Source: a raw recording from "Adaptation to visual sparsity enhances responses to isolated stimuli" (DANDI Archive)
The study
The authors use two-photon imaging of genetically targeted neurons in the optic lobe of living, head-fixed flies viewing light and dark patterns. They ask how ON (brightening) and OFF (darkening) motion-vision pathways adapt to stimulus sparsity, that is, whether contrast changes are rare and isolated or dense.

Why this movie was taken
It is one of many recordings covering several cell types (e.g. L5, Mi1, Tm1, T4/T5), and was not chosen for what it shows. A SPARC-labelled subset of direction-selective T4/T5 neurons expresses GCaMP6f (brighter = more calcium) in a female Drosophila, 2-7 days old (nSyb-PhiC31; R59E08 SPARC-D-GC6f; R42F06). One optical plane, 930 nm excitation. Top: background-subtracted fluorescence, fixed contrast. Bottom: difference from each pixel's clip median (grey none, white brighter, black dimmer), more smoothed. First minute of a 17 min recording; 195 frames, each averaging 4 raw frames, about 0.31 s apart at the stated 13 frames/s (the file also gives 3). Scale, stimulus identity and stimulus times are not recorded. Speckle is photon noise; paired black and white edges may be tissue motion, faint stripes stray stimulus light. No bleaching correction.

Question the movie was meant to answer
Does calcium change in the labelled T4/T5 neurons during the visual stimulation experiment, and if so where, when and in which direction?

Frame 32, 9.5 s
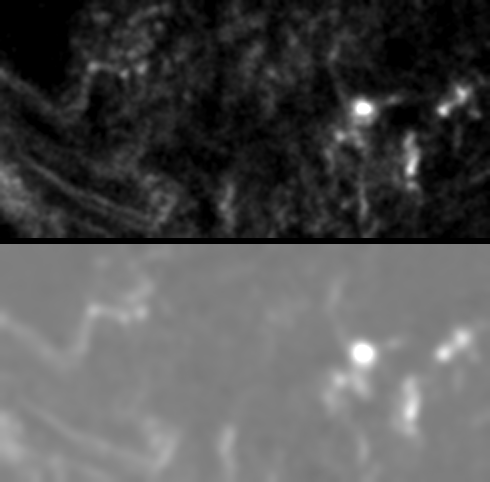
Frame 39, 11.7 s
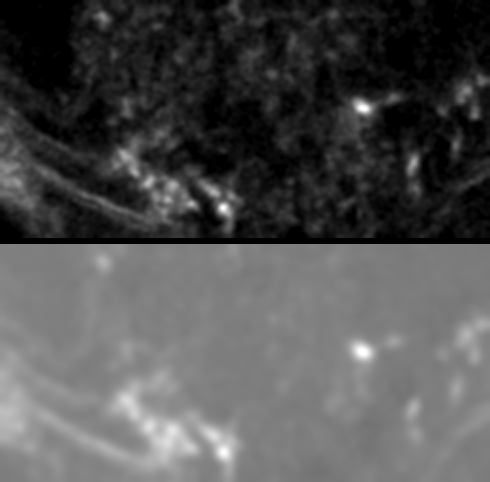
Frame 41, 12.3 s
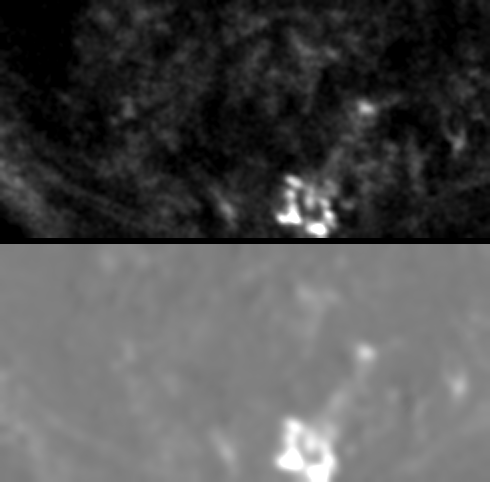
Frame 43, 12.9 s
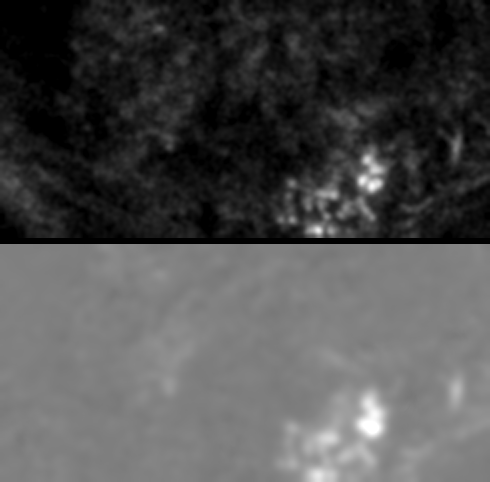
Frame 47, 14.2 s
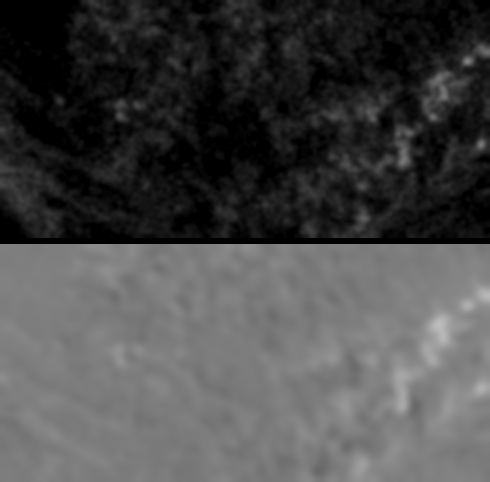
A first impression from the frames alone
Two sets of T4/T5 arbors alternate from bout to bout, whichever way the wave travels. Seen: bouts begin near 8.6, 20.6, 32.9, 45.2 and 57.5 s. The tract fibres, the winding fibre and a short upright lower-margin fibre appear in bouts 1, 3 and 5 and are absent or weak in bouts 2 and 4. The hooked process is strongest in bouts 1 and 3. The tailed process, the late puncta pair and the short horizontal fibre near the far margin appear in bouts 2 and 4. Waves run toward the far margin in bouts 1 and 2 and away from it in bouts 3 and 4, so membership follows bout parity rather than wave direction. Established: T4 responds to bright edges and T5 to dark edges, and their axons reach the lobula plate by different routes. Inference: the cycle could be two directions times two contrast polarities, so the two sets could separate T4 from T5, with the tract fibres belonging to one type. Exceptions: the elongated process is active in both kinds of bout, a weaker process lies at the hooked position in bout 2, and the left-edge fibres are also raised in the first seconds. Only about one full cycle is seen, and a parity-locked focal shift could mimic part of this.

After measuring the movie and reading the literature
Two neuron sets alternate with brightening and darkening
In a fly's motion-detecting nerve cells, 17 of the 20 spots with a clear preference favoured the same one of two alternating activity bursts both times, and light leaking into two sister recordings suggests that one burst follows the screen brightening and the other follows it darkening.

T4 and T5 are the fly's first direction-selective neurons; T4 signals moving brightening edges and T5 darkening ones. This movie labels a sparse mixture of both without a stimulus record. The decisive tests, the stimulus log, the remaining 16 minutes, type-specific labels and fibre tracing, could not be run.

Seen: five bouts start about 12.3 s apart. Peak maps agree between bouts of the same parity (0.33 to 0.43) and disagree otherwise (-0.05 to -0.22), beyond all 500 spatial shifts. Of 20 spots with a clear preference, 17 kept it from the first pair of bouts to the second; but only 11 of 36 spots are cleanly in one set, and 16 answer a single bout, as direction-tuned cells might. Waves run one way in bouts 1-2 and back in 3-4, so parity is not direction.

The member list needs trimming. The winding fibre is cleanly odd and the tract fibres odd-biased; the tailed process and puncta pair are cleanly even. The hooked process is strong in bouts 3 and 4, the upright fibre is active in every bout, and the swelling and forked process are only biased.

Inferred: the cause is contrast polarity. Screen light adds photon noise even after background subtraction. In both sibling T4/T5 movies this noise rises from about 8, 32 and 57 s and falls from about 21 and 46 s, matching the main bouts: odd brightening, even darkening. Tm1, an OFF cell, responds three to seven times more in the even windows.

Against: the main movie's noise does not show the light, nor does Tm1's, so polarity is borrowed from other flies that appear to share the timing. Tm1 has two peaks per dark window. One sibling repeats the parity map (0.57; 12 of 13 spots) and one does not (-0.01; 6 of 8). T4/T5 identity of any fibre is untested; known routes differ.

Processing: averaging four frames and smoothing blur fast timing and merge neighbours, which can make boxes look mixed but would not create alternation 12 s apart. Median subtraction is the same for every frame. The one-minute excerpt is the main weakness, since about one full cycle is seen, and a single plane cannot rule out a small focus shift; quiet-gap structure stays stable (0.81-0.96).

This is expected biology. Sorting mixed T4/T5 recordings by edge polarity is routine (PMC13211874), and the source abstract uses the same division. What is left is a practical point: photon noise recovers missing stimulus timing in two of the four movies where it was measurable.

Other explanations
1. Direction alone (T4/T5 subtypes): would pair 1-2 and 3-4; that pairing gives -0.16 and 4 of 36 spots, against 11 of 36 for parity. Rejected as cause of parity, but it fits the 16 single-bout spots. About 0.04.
2. Parity-locked focus shift: quiet-gap pattern 0.81-0.96, drift at most 0.8 px. The lowest values (0.81-0.85) all involve the 18.5-20.3 s gap, which still holds decaying signal from the elongated process, but a small axial part cannot be excluded without a static marker. About 0.05.
3. Chance from about one cycle: only three pairings of four bouts exist; bout 5 (2.2 s seen) joins 1 and 3 (0.40, 0.33) and the spatial null is exceeded, but one sibling fails. About 0.04.
4. Stray light mimicking signal: would be diffuse or striped, not branched, and plateaus would last 8 s or more, whereas bouts are transient. About 0.02.

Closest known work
Nearest: PMC13211874 (passages read). T4/T5 recordings start with ON and OFF edges in four directions and pixels are sorted as T4 or T5 by contrast selectivity. Same logic; dense label and axon terminals there, sparse label with fibres here. Left as new: at most that some fibres, not only endings, sort by bout.
PMC7069908 (passages read): reports from Maisak et al. 2013 that T4 answers ON and T5 OFF edges; type-specific drivers.
PMC5582866 (passages read): ON and OFF edges used to measure T4 and T5 direction selectivity separately; no sparse mixed arbor map.
PMC6797552 (passages read): T4 fibres use second-chiasm bundles, T5 fibres use sheets; anatomy only.
PMC5047565 (passages read): terminal maps for grating direction, not polarity.

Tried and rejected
Screen brightness from the main movie's dark corner: a first pass looked suggestive (SD 0.0022 bright v 0.0012 dark) but failed after removing outliers and shifting, although the same kind of measure works in both siblings (rho 0.93 between them).
Tm1 noise as a light reporter: flat; its calcium response was used instead.
L5 as polarity check: clip starts 1.0 min in, phase unknown, and the noise measure returned no values.
Hooked process and upright fibre as odd-set markers: mixed.

